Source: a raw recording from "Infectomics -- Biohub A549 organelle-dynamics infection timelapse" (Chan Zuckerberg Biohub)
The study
The archive holds 3D timelapses of live A549 human lung adenocarcinoma cells carrying fluorescent reporters, uninfected or infected with Zika or dengue virus, filmed on Mantis, a combined label-free and light-sheet microscope. With this marker there are 45 dengue fields (five wells) and 9 uninfected fields (one well).

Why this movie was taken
It is one field of that collection, not chosen for what it shows and possibly uneventful. Cells received dengue virus at MOI 5. Left panel: fluorescence, green = SEC61B (endoplasmic reticulum), magenta = pAL40 (viral infection reporter). From general knowledge, not the record, flavivirus sensors of this kind are anchored in the endoplasmic reticulum and move into the nucleus once the viral protease cuts them. Right panel: label-free phase of the same field, one plane. 67 frames, 30 min apart, from 3 h to 36 h after infection (taking the archive's 'hours post perturbation' as the first frame); 0.227 µm per pixel. Fluorescence is a projection that may not span the cells' whole depth, shown with fixed contrast and gamma 0.7; the brightest parts can saturate. Bleaching, drift and focus are uncorrected. Fields of one well can overlap.

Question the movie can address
Do the reporter's location, the endoplasmic reticulum and the cells' shape or number change over the recording and, if so, when and in which cells?

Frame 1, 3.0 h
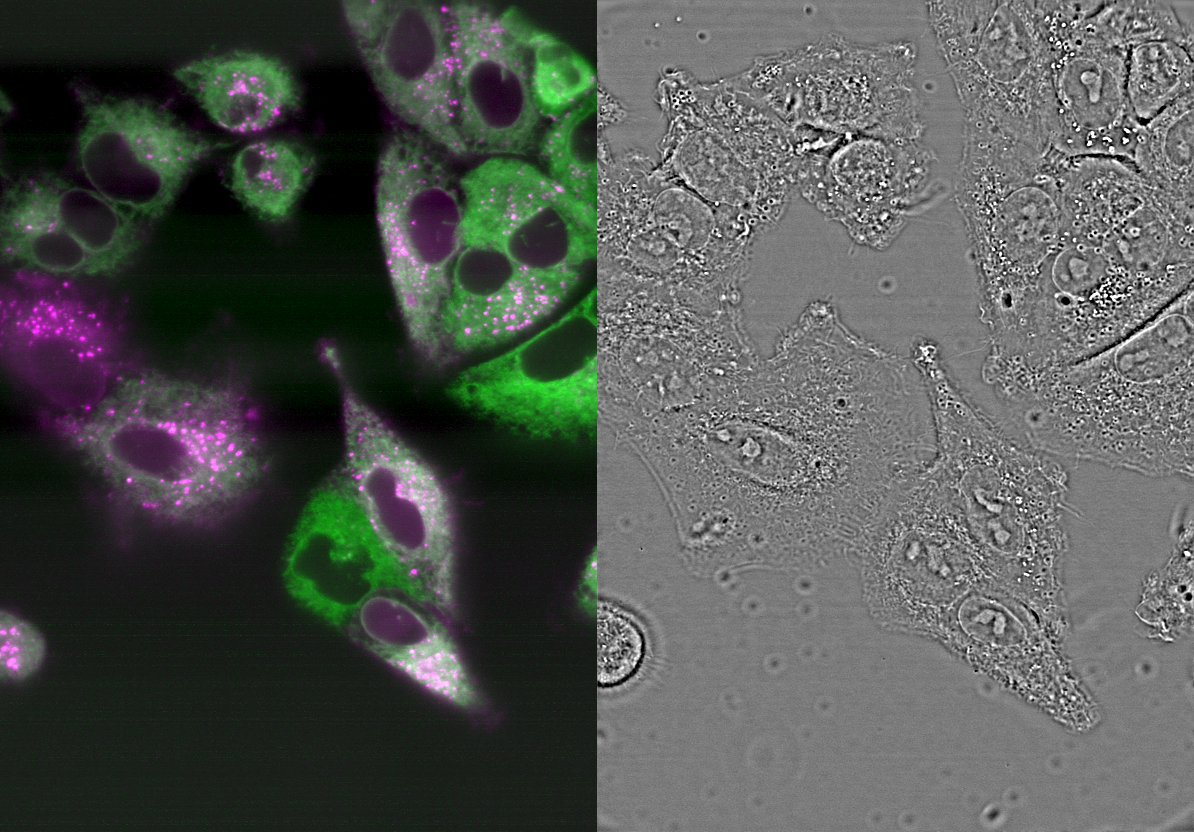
These A549 lung epithelial cells carry SEC61B, a subunit of the ER's protein-translocation channel, as an ER marker, together with a reporter meant to reveal dengue protease. Dengue makes its polyprotein at the ER and copies its genome in membrane pockets remodelled from it. Its NS2B-NS3 protease cuts the polyprotein on the cytosolic side, and if pAL40 is a typical ER-anchored sensor, the same cut would free its fluorescent part to enter the nucleus. The experiment therefore asks which cells build up active protease, when, and what becomes of their ER and shape.

At 3 h there is no clear sign of cleavage. Nuclei are darker than the surrounding cytoplasm, with only a weak reporter haze that could be out-of-focus light or a little uncut leakage. SEC61B fills a reticular cytoplasm and outlines the nuclear envelope. The reporter overlaps it diffusely but also collects in bright cytoplasmic puncta, probably lysosomes or aggregates of overexpressed protein rather than viral structures this early.

Expression is uneven: one cell in the central trio is rich in SEC61B with almost no reporter, while a cell at the left edge shows the reverse, so some cells could be infected yet report poorly. Most cells are spread, with distinct nucleoli; one at the left edge is round, either dividing or poorly attached.

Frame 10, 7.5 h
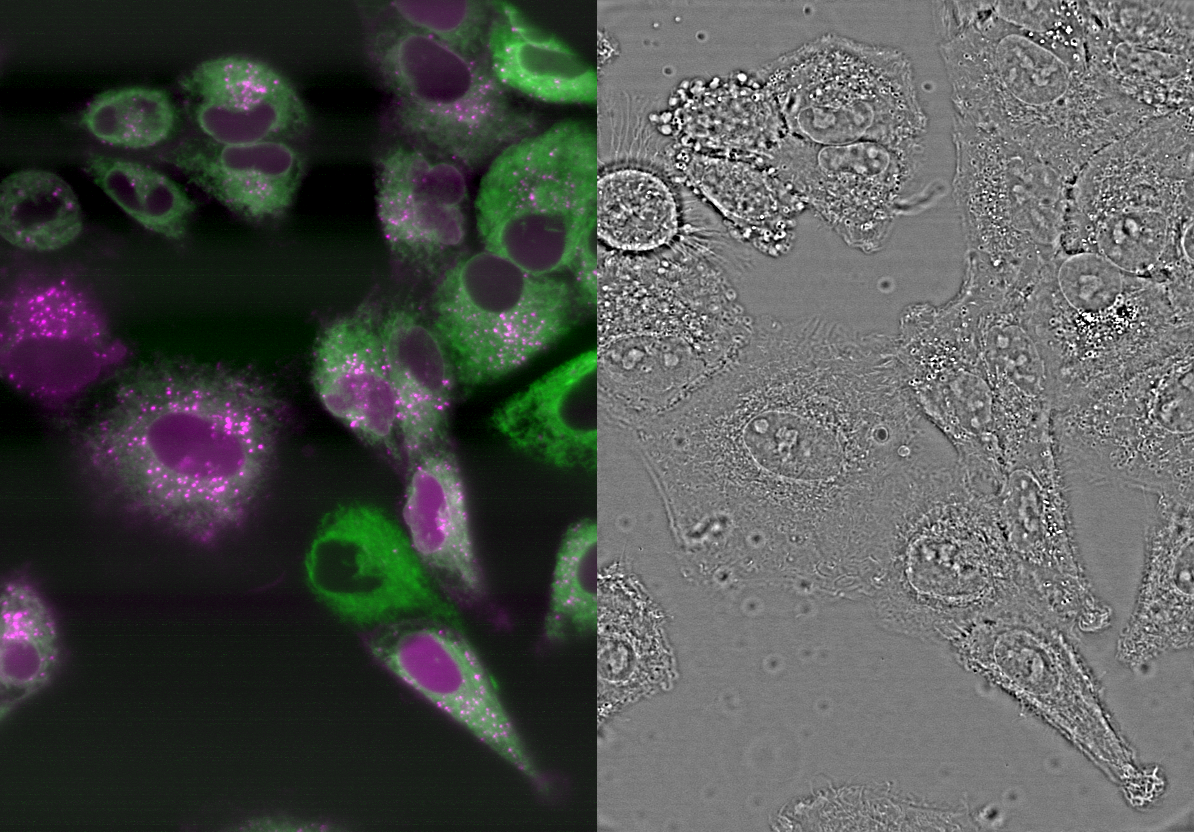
Reporter is starting to build up in the nuclei of some cells, as expected if viral protease is beginning to cut it loose from the ER. The large central cell and the lower spindle-shaped cell show this gradually without dividing, so mitotic mixing is unlikely to explain it; in the spindle cell nuclear reporter roughly doubles between 4.5 and 7.5 h while the cytoplasmic signal weakens. No nucleus fills over this period in two uninfected fields of the same experiment, which argues against general leakage or rising expression. In other dengue-infected cells a related ER-anchored sensor began to enter nuclei at about 8 h (PMC9640912), so the timing is plausible. The SEC61B-rich, reporter-poor cells keep dark nuclei, which does not rule out infection.

Cell division continues. The upper cell of the central trio and its neighbour in the right cluster each produce two daughters between 5 and 6 h. An upper-left cell rounds by 7 h and forms two blebbing daughters by 7.5 h, while its neighbour rounds with retraction fibres, probably in mitosis. The round left-edge cell spreads by 4 h, so it was not dying. SEC61B stays reticular in interphase cells, with no evident ER remodelling.

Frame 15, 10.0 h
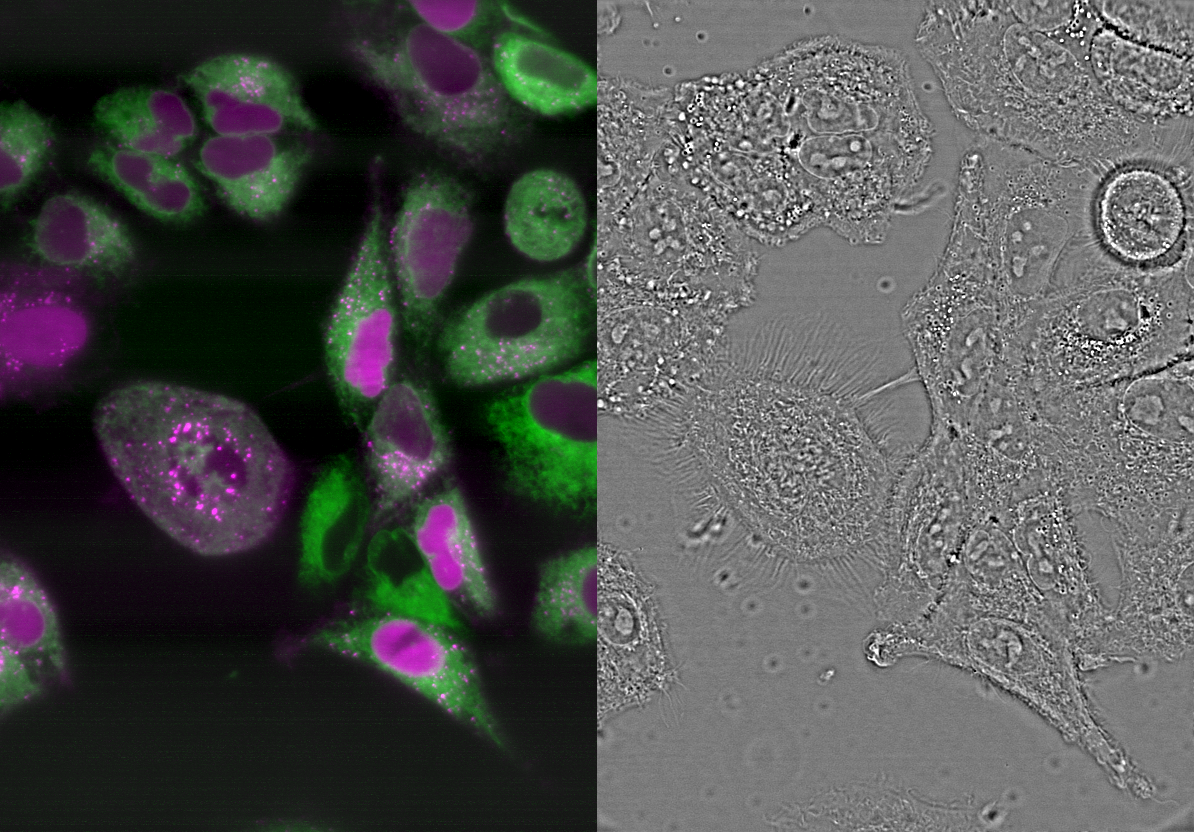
Several cells have moved more reporter into their nuclei, which fits growing protease activity; uninfected fields keep dark nuclei at this time, so leakage alone is unlikely. The upper-left cell of the central trio and the lower trio cell, the two daughters of the division at 5.5–6 h, fill together and are about equally bright by 10 h. The dim cell wedged between them is a daughter of the right-cluster cell that divided alongside, and its own sister is also still dim. Sisters therefore keep step while touching neighbours differ, as expected if daughters inherit a similar viral load or reporter supply. The spindle cell and the reporter-rich cell at the left edge also brighten in the nucleus.

The large central cell fills its nucleus until 9.5 h, then enters mitosis by 10 h. Its nuclear envelope opens, and reporter spreads through the cell around dark gaps that are probably chromosomes. The nuclear pool was therefore mobile rather than chromatin-bound. This loss of nuclear signal does not mean protease activity fell.

The SEC61B-rich, reporter-poor cell lines up chromosomes at 9 h and divides by 9.5 h; its daughters' nuclei stay dark. The upper-left rounded cell divides by 8 h, confirming mitosis, and another rounds near the right edge at 10 h. Interphase ER shows no clear remodelling.

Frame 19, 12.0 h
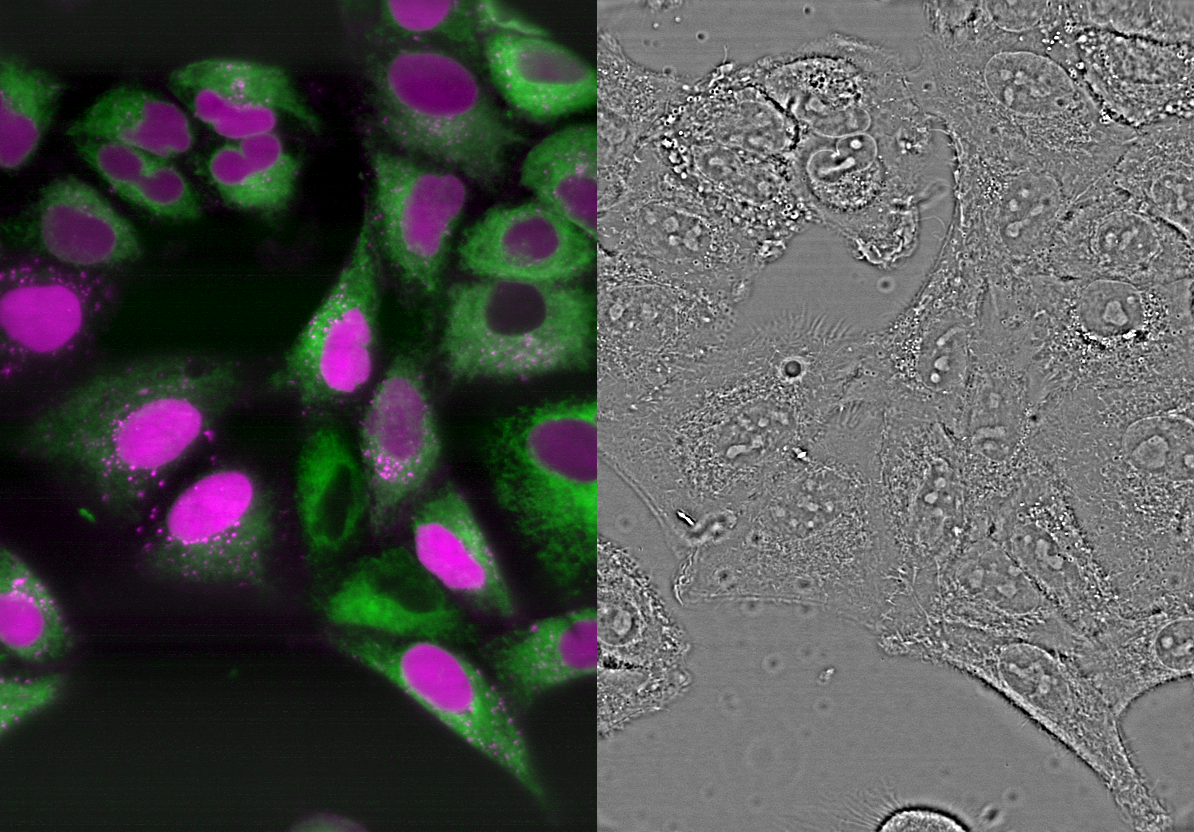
The nuclear reporter pool survives division and is quickly re-imported. The large central cell has split into two daughters still joined by a bridge at 10.5 h, with reporter spread through both. By 11 h both have flattened, and their reformed nuclei hold bright reporter. Refilling within about 30 min is most simply explained by import of fragment already cut before mitosis, so the twin bright nuclei need not mean a fresh burst of cleavage. Reporter puncta stay outside the nuclei, gathered between the sisters at first.

Nondividing cells also keep accumulating nuclear reporter. The left-edge cell's nucleus strengthens as its cytoplasmic haze fades, and the large upper cell brightens mostly after 11 h. The SEC61B-rich daughters and one right-cluster cell keep dark nuclei.

The rounded right-edge cell divides by 10.5 h; its daughters gain only moderate nuclear signal. A flat cell at the lower edge rounds by 12 h, probably for mitosis. Cells thus still cycle and spread, with no clear ER remodelling.

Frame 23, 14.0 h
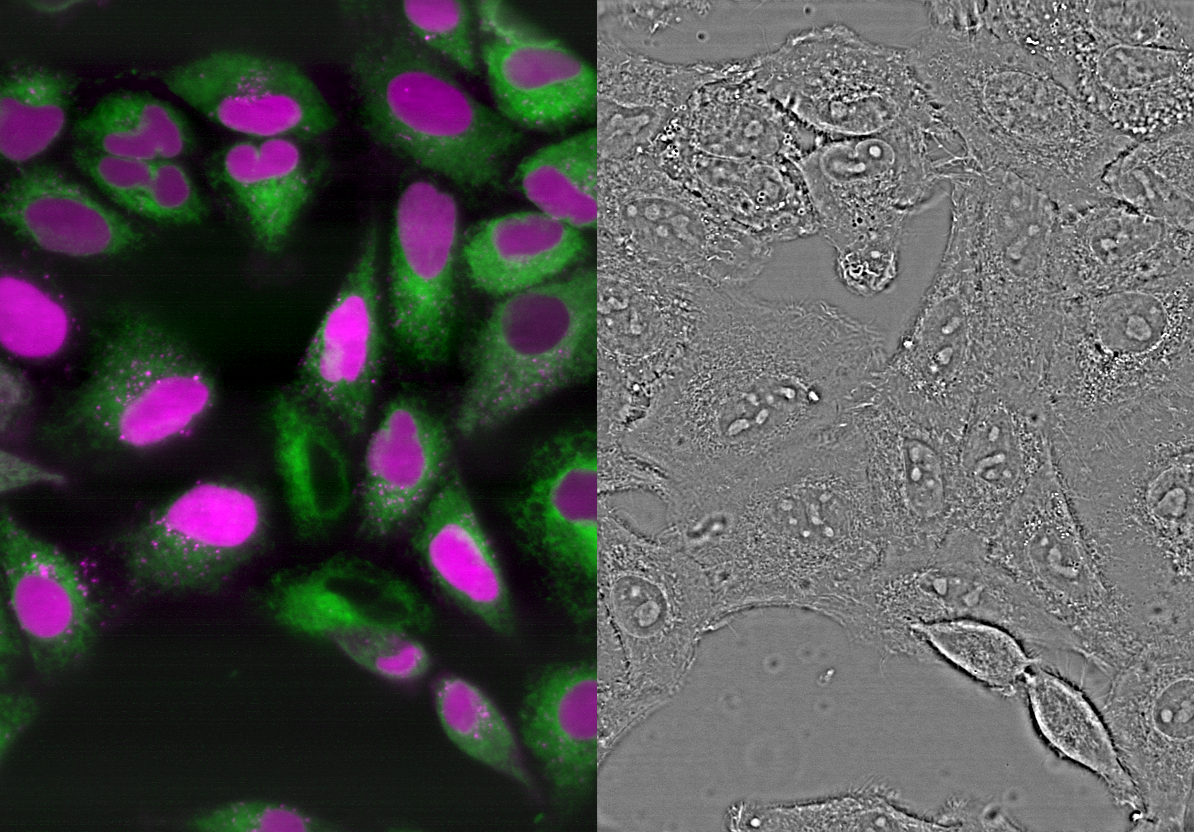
Reporter release is spreading into cells that lagged, consistent with protease building up at different times in different cells. The dim cell between the trio sisters now gains nuclear reporter, mostly from 13 h, and its own sister above brightens to about the same level, so their earlier dimness was a delay of several hours shared by the pair rather than resistance. The paired upper-left cells, the large upper cell and, faintly, the right-cluster cell also brighten. Nuclei in uninfected fields remain dark over the same hours, so this broad rise depends on infection rather than on leakage or expression alone. The SEC61B-rich daughters stay dark, and with so little reporter they say little about infection.

The spindle-shaped cell repeats the mitotic cycle seen earlier: at 13.5 h it rounds up and its nuclear reporter disperses, and by 14 h two bridged daughters are already concentrating reporter in their nuclei. Nuclear accumulation therefore does not prevent division. The rounded lower-edge cell is flat by 12.5 h, but the field edge hides whether it divided. Interphase ER remains reticular, with no clear collapse or cell death.

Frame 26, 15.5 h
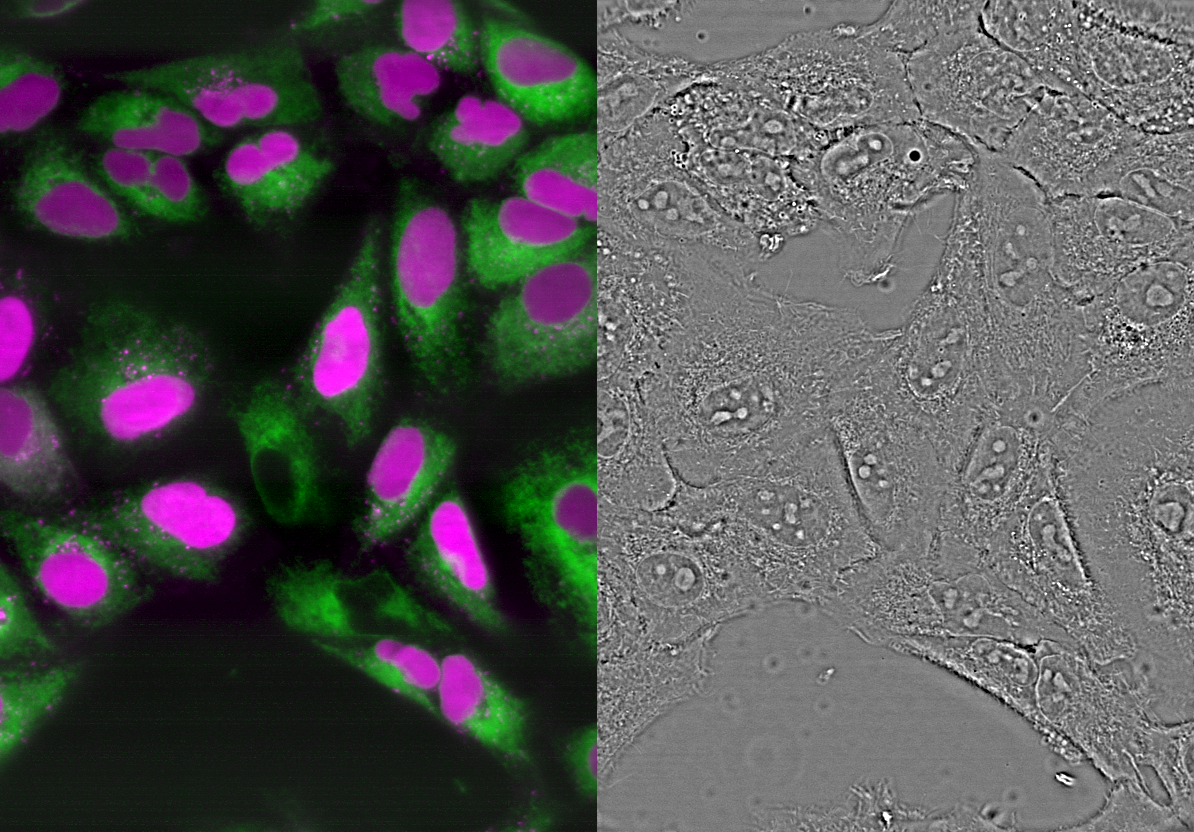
These cells remain fit enough to divide quickly even with large nuclear reporter pools. The large upper cell is flat at 14 h, then rounded at 14.5 h, with its reporter dispersed around a dark area that is probably condensed chromosomes. By 15 h it has formed two daughters with reporter already concentrated in compact nuclei. They flatten by 15.5 h, and their nuclei become larger and lobed as they re-expand. This is the third such disperse-and-refill cycle, again best explained by re-import of existing fragment. The spindle cell's daughters also spread, and their nuclei enlarge and brighten.

The right-cluster cell gains nuclear reporter without dividing, so release continues in late responders; nuclei in uninfected fields still show no such gain. A SEC61B-poor cell moving in at the left edge has reporter in both nucleus and cytoplasm, suggesting incomplete release. The brightest nuclei are near saturation, so further accumulation there could be missed. The SEC61B-rich daughters keep dark nuclei, and interphase ER shows no clear collapse.

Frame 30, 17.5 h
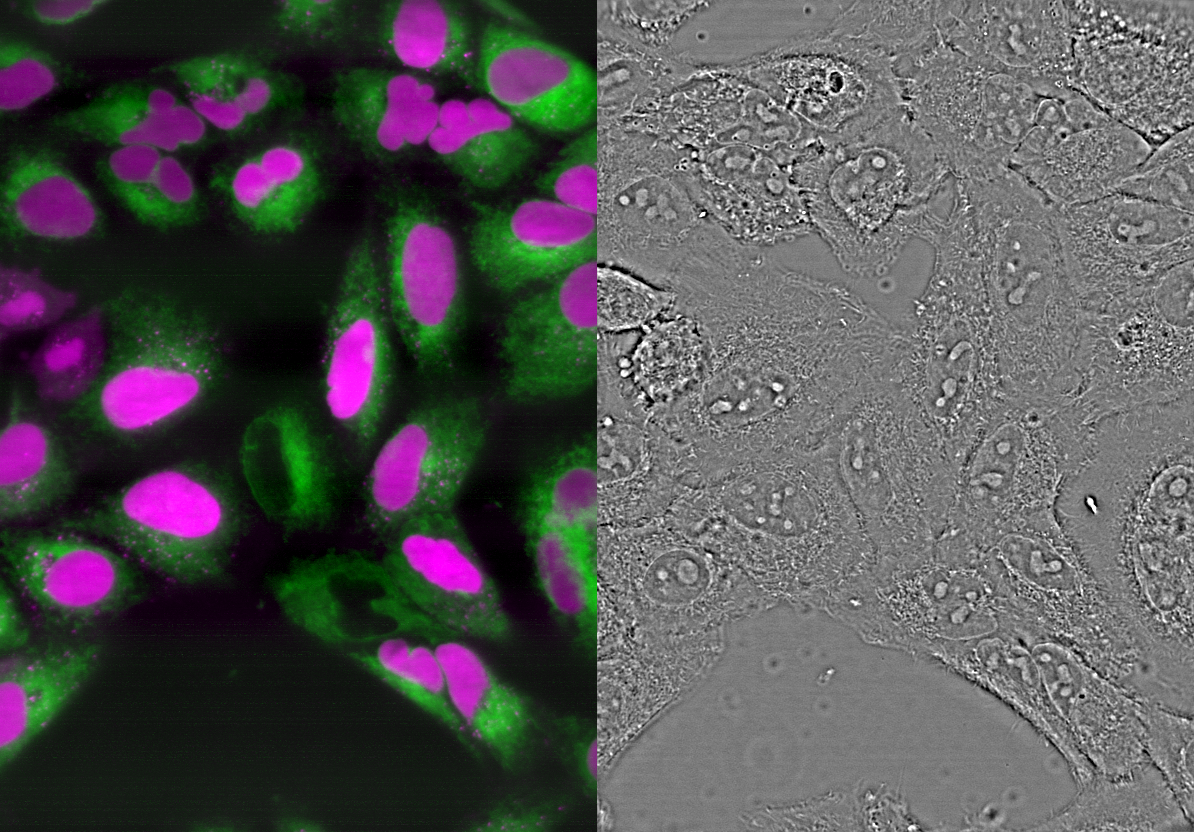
The reporter-rich left-edge cell now divides and supplies the clearest view yet of the nuclear pool being rebuilt. Its nucleus stays full through 16.5 h. By 17 h the cell has rounded and reporter fills it almost evenly, and by 17.5 h two daughters have brighter nuclei within a cytoplasm that still holds much reporter. This looks like re-import caught midway, in a fourth disperse-and-refill cycle, so it still says little about new cleavage.

Just below, the SEC61B-poor arrival loses most of its cytoplasmic haze as its nucleus brightens without division, as expected if remaining reporter is still being cut.

Nuclei in the recently divided upper cells remain lobed two hours after spreading, so re-expansion alone does not explain that shape. The SEC61B-rich daughters stay nuclear-dark. In one, ER remains packed along one side of the nucleus, which could be ordinary polarity or uneven thickness rather than viral remodelling. No cell clearly dies.

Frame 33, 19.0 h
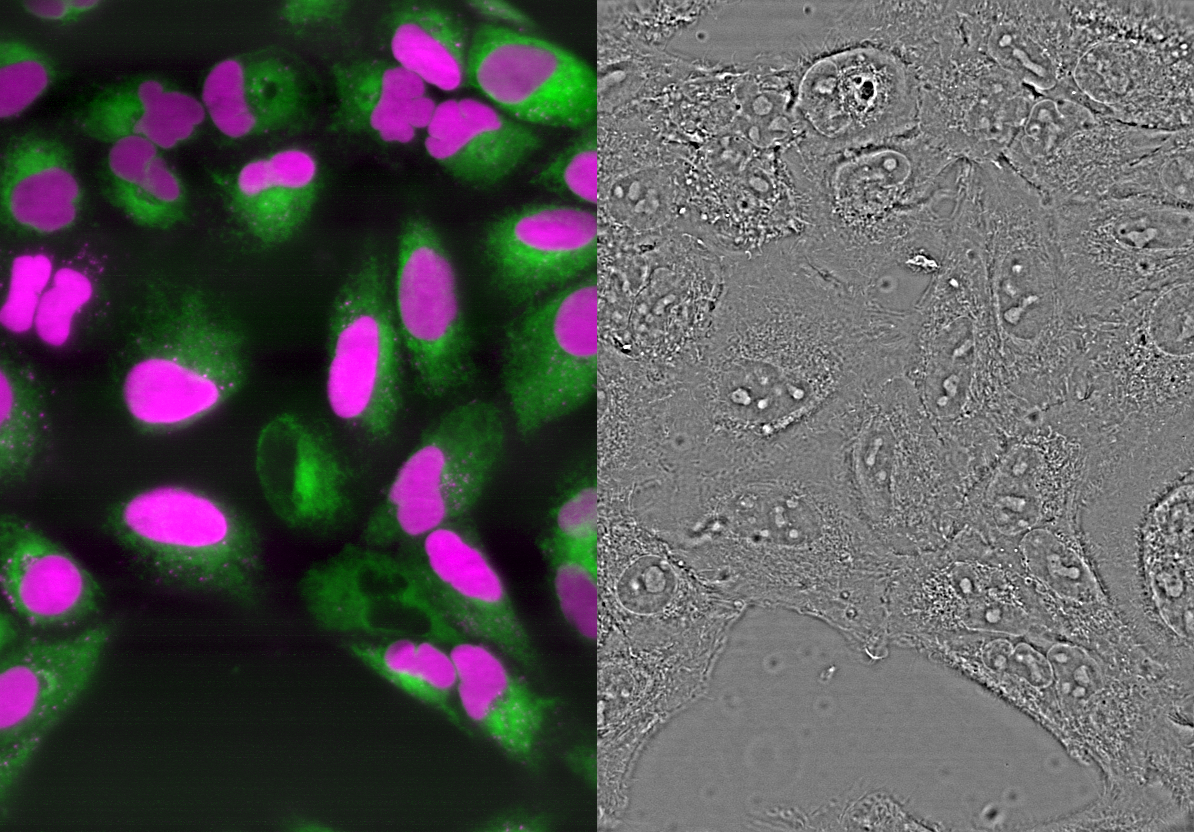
The left-edge daughters finish rebuilding their nuclear reporter pool, supporting the earlier reading of re-import caught midway. By 18 h their cytoplasm has largely cleared, leaving puncta and two intensely filled nuclei, which enlarge as the cells flatten. No new division is clear in this interval.

Nuclear shape now changes without division. The reporter-filled nucleus in the late-filling cell between the trio sisters is oval at 17.5 h, becomes uneven at 18 h and is deeply indented by 18.5–19 h, with SEC61B-rich cytoplasm beside the indentation; the cell next to it, just above the spindle cell's daughters, keeps a smooth, elongated nucleus. Perinuclear crowding by ER or cytoskeletal pulling could deform it; viral remodelling is possible but unproven.

An upper-left cell retracts and rounds, mostly after 18.5 h. Its nucleus becomes a crescent beside an SEC61B-poor inclusion already visible in phase at 17.5 h, perhaps a vacuole or engulfed material. The SEC61B-rich daughter's one-sided ER persists and looks slightly more compact, while its nucleus stays dark. There is still no clear death.

